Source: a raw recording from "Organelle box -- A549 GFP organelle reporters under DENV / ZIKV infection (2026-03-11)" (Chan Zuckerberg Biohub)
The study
Live A549 human lung adenocarcinoma cells, each well carrying one GFP-tagged organelle marker, were imaged in 3D every 6 h on a spinning-disk confocal in two uninfected wells, a Dengue-virus-infected well and a Zika-virus-infected well. The collection allows organelle markers to be compared across these conditions.

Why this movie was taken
It is one uninfected control field (well A1) among 36 fields with this marker; nobody chose it for what it shows, and it may be uneventful. Two grey panels show the same field. Left: GFP-tagged MAP1LC3B, a marker for autophagosomes, as a maximum projection that may not span the cells' whole depth, at gamma 0.7 and fixed contrast; the brightest parts can saturate. Right: label-free phase, one plane. Scale 0.353 µm per pixel. Only 4 frames, at 0, 6, 12 and 18 h after the first, so cells can move, divide or detach unseen between them. In infected wells filming began a few hours after virus was added. Bleaching, drift and focus are not corrected. Fields of one well may overlap and are not independent replicates.

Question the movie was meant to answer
Without virus, what do the distribution and brightness of the MAP1LC3B reporter and the cells' shape, number and position look like over 18 h, and does anything change?

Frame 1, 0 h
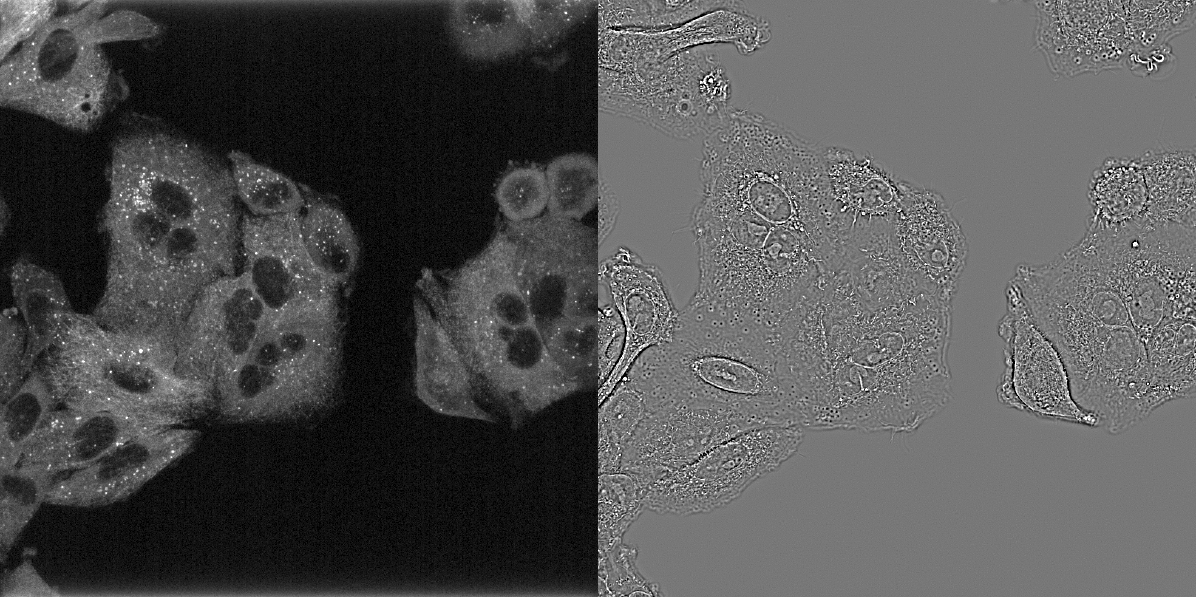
These A549 lung epithelial cells are running basal autophagy, and the GFP-MAP1LC3B reporter shows two pools of the protein. LC3 that is not membrane-bound gives the cytoplasmic haze, while bright puncta probably mark LC3 conjugated to phosphatidylethanolamine on autophagosome membranes, though protein aggregates could look similar. Autophagosomes normally enclose worn organelles and proteins, then move along microtubules toward lysosomes near the nucleus and fuse. Puncta number therefore reflects formation minus clearance, and alone cannot report flux.

Without virus, this field asks how far that balance, and the cells themselves, drift over 18 h, as a baseline for Dengue and Zika infection.

Now the cells sit in spread, flat islands covering a little over half of the field, so they have room to migrate and divide. Most carry scattered puncta, in differing numbers, at roughly 29 bright ones per 1000 µm² of cell. The densest cluster lies in the central island beside a large oval nucleus, which fits dynein-driven transport toward the centrosome. Two smaller nuclei pressed together along a straight cleft adjoin it, and whether all three share one cell or two cells overlap is unclear. Nuclei hold less reporter than cytoplasm, and a faint fibrous texture in some cells may be LC3 along microtubules. Several cells appear multinucleate or have lobed nuclei, perhaps from failed cytokinesis. Two rounded neighbours on the right-hand island could be recent daughters or weakly attached cells; one frame cannot decide.

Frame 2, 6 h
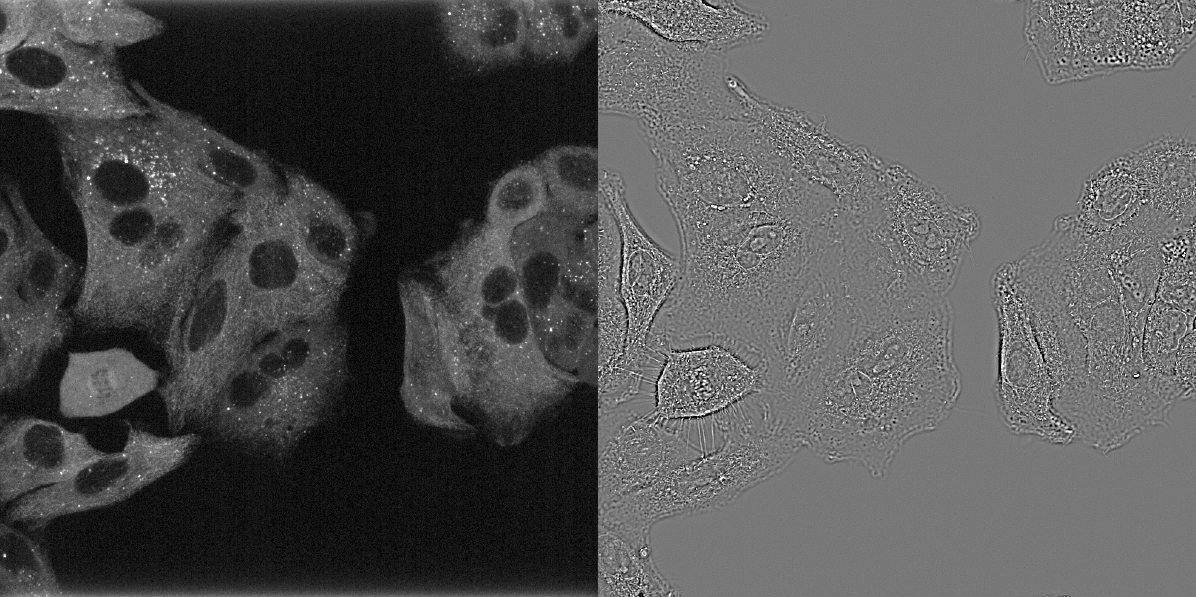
One cell has entered mitosis, so this uninfected population is still cycling. The compact, angular cell at the lower left of the central island has pulled in its margins, leaving retraction fibres on the substrate. Its nuclear outline is gone: two slightly brighter bands flank a dimmer central zone about 5 by 11 µm, probably a metaphase plate excluding the reporter between half-spindles to which LC3 may bind, though early anaphase is possible. It may be the spread, fibrous-textured cell that lay here at 0 h, but the gap hides the transition. That cell was already brighter than most, so high reporter content, with only a small gain from thickness, can explain its brightness. Its puncta are about a third as dense as in that spread cell. CDK1 represses autophagosome formation in mitosis while existing LC3 puncta last about half an hour (PMC7138195), which could explain this.

Across the field, puncta density has also fallen by about a third, to roughly 20 per 1000 µm², with little loss of diffuse reporter; formation, clearance or sampling depth could differ. Beside the dense puncta there are now two large clear nuclei as well as the fainter touching pair, so a cell has either divided unseen or slid in. Neighbouring cells have migrated and respread, and the rounded right-hand pair has flattened.

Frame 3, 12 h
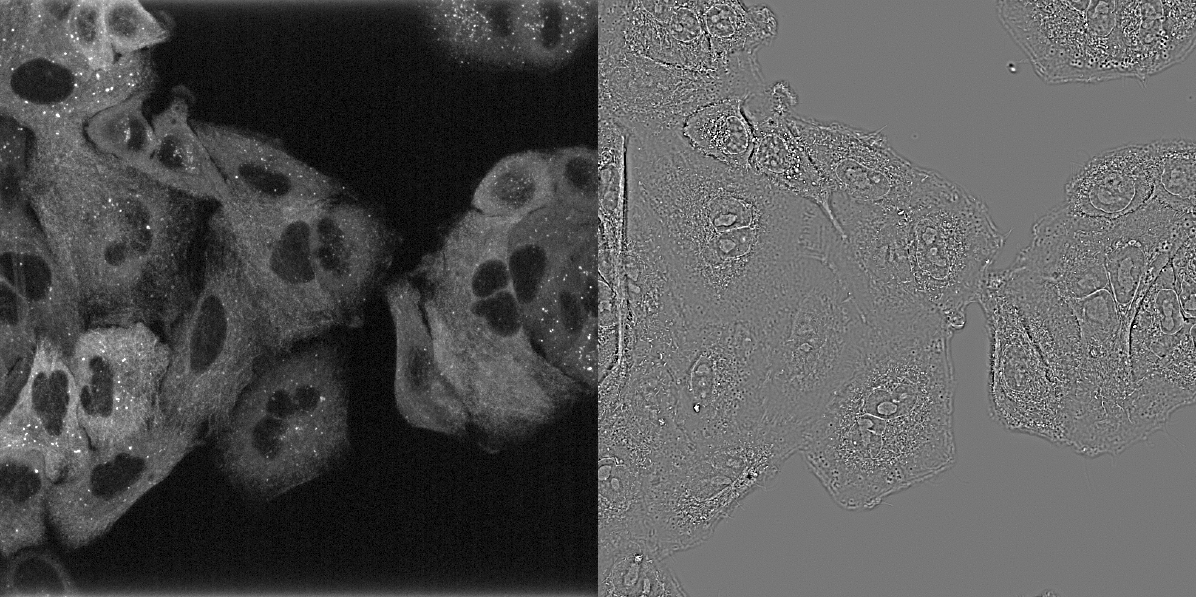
The mitotic cell has probably completed division and its daughters have returned to interphase. Two adjoining, similarly bright cells now occupy its place, with the gap and retraction fibres gone. Both again exclude the reporter from their nuclei and carry distinct puncta, about as densely as the spread cell there at 0 h, consistent with nuclear envelopes reforming and autophagosome formation resuming after mitosis. Their lobed nuclei could reflect uneven chromosome segregation or recent envelope reassembly, but anaphase went unseen and an incoming neighbour remains possible.

Both large clear nuclei beside the dense puncta have gone from their former place. Two compact, thick cells have appeared just above, each with a tight puncta cluster against its nucleus, so they may be the same puncta-rich cells retracted, or daughters or migrants. The touching pair of nuclei stays behind in a flat cell with few puncta, which suggests a separate binucleate cell. Two bright compact cells at the upper-left edge, where one thick narrow cell lay at 6 h, could be daughters too.

The central island's leading margin has reached the right-hand island and touches it along a short stretch, while the lower central multinucleate cell persists. Cells now cover about 70% of the field while puncta density stays near 18 per 1000 µm². Puncta thus vary with cell state and position without virus.

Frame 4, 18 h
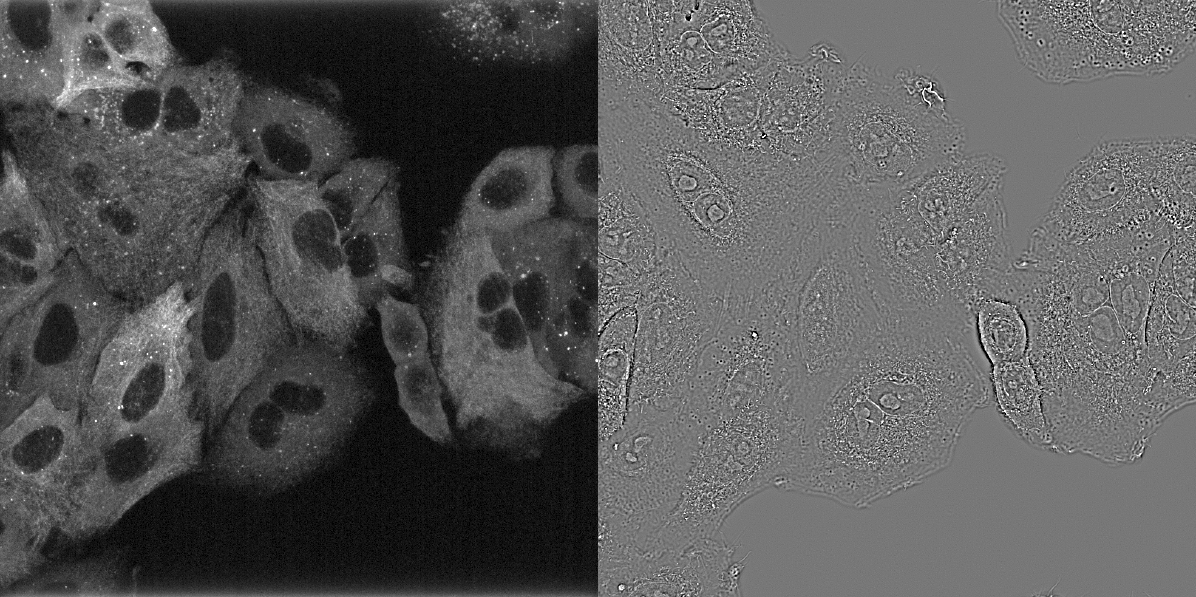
Another cell has probably divided: the single narrow cell bordering the right-hand island has been replaced by two small ones in tandem, each with a nucleus. Their strong phase edges suggest they are thick and not yet respread, as recent daughters would be, though mitosis went unseen and an incoming cell is possible. At the central island's leading edge, two nuclei separated by a dark seam now replace one lobed nucleus, so a third division is possible. The two islands, touching narrowly at 12 h, are now joined along a broad front.

The two compact cells have lost that shape. They may now be the paired nuclei near the upper margin, ringed by many small puncta in spread cytoplasm, although a binucleate cell is equally possible. Nuclei in the brightest lower-left cells are now smooth ovals; if these are the earlier daughters, lobing was probably temporary.

The large flat cell that holds the touching nuclear pair shows a fibrous reporter texture, perhaps along microtubules. Without virus, puncta and brightness keep differing between cells and diffuse reporter has hardly changed, but puncta density, near 17 per 1000 µm², is well below that at 0 h. Since 6 h puncta number has grown roughly with cell-covered area, now about 77% of the field. Cells migrate, respread and probably divide. Autophagic flux remains unmeasured.

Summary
GFP-MAP1LC3B reports a soluble cytoplasmic pool and bright puncta, probably autophagosomes, whose number reflects formation minus clearance. At 0 h the A549 cells formed separate islands, with puncta numbers differing between neighbours and the densest cluster beside a large nucleus in the central island. By 6 h a cell in that island was in mitosis, probably metaphase: its margins were retracted onto fibres, its nuclear outline was gone and it had few puncta. Puncta density across the field had fallen by about a third. By 12 h two bright, adjoining interphase cells with puncta occupied the mitotic cell's place, probably its daughters; two compact cells with juxtanuclear puncta had appeared above the former cluster; and the central and right-hand islands had made contact. By 18 h two small cells had replaced the narrow cell bordering the right-hand island, probably after a second division, and the islands were broadly joined. Cell cover rose from about 55 to 77% of the field. The cells thus remodelled their contacts and kept cycling while maintaining basal LC3 puncta, though cytokinesis and puncta turnover themselves went unseen.

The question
This movie answers the question partly. Puncta persist in all four frames and vary between cells, but their density falls from about 29 to 20, 18 and 17 per 1000 µm² of cell at 0, 6, 12 and 18 h. Most of the fall comes by 6 h; later, puncta number grows roughly with cell area. Diffuse brightness hardly changes (about 7% lower), and puncta look no more blurred, so bleaching or defocus alone is an unlikely cause, although cell thickness and sampling depth remain possible. Two other uninfected fields, one in this well and one in another, also end lower (32 to 20 and 26 to 20), with different timing, so a decline can occur without virus. The cells at the upper right run the other way, gaining puncta by 12 h. Cells change shape and position throughout; mitosis is clear at 6 h, and probable daughters appear at 12 and 18 h. Net cell number is uncertain because cells cross the edges. Three fields cannot define the baseline, and flux was not measured.

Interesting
1. A right-hand cell keeps two nuclei and a small nuclear lobe or micronucleus in all four frames; the third nucleus beside them belongs to a dimmer neighbour. A lower central multinucleate cell and a touching nuclear pair in the central island also persist. They may be polyploid cells that have left the cycle. I am confident that they persist and unsure about arrest, since 18 h is short. A membrane label, DNA content and EdU would test this.

2. The mitotic cell has about a third of the puncta density of the spread cell there at 0 h, whereas its probable daughters have as many or more. Autophagosome synthesis is known to pause in mitosis under CDK1 (PMC7138195), but rounding may also hide puncta. My confidence is moderate to low, from one cell. Imaging every few minutes with a chromatin marker and an early marker such as ATG13 would test formation directly.

3. In the right-hand binucleate cell, puncta density falls at every frame, about fivefold over 18 h, while diffuse reporter stays similar and looks finely fibrous by 12–18 h. LC3 may associate with microtubules, or organelles may exclude the soluble pool in streaks. My confidence in the mechanism is low. Tubulin co-labelling, nocodazole and a lipidation-deficient LC3 G120A reporter would help.

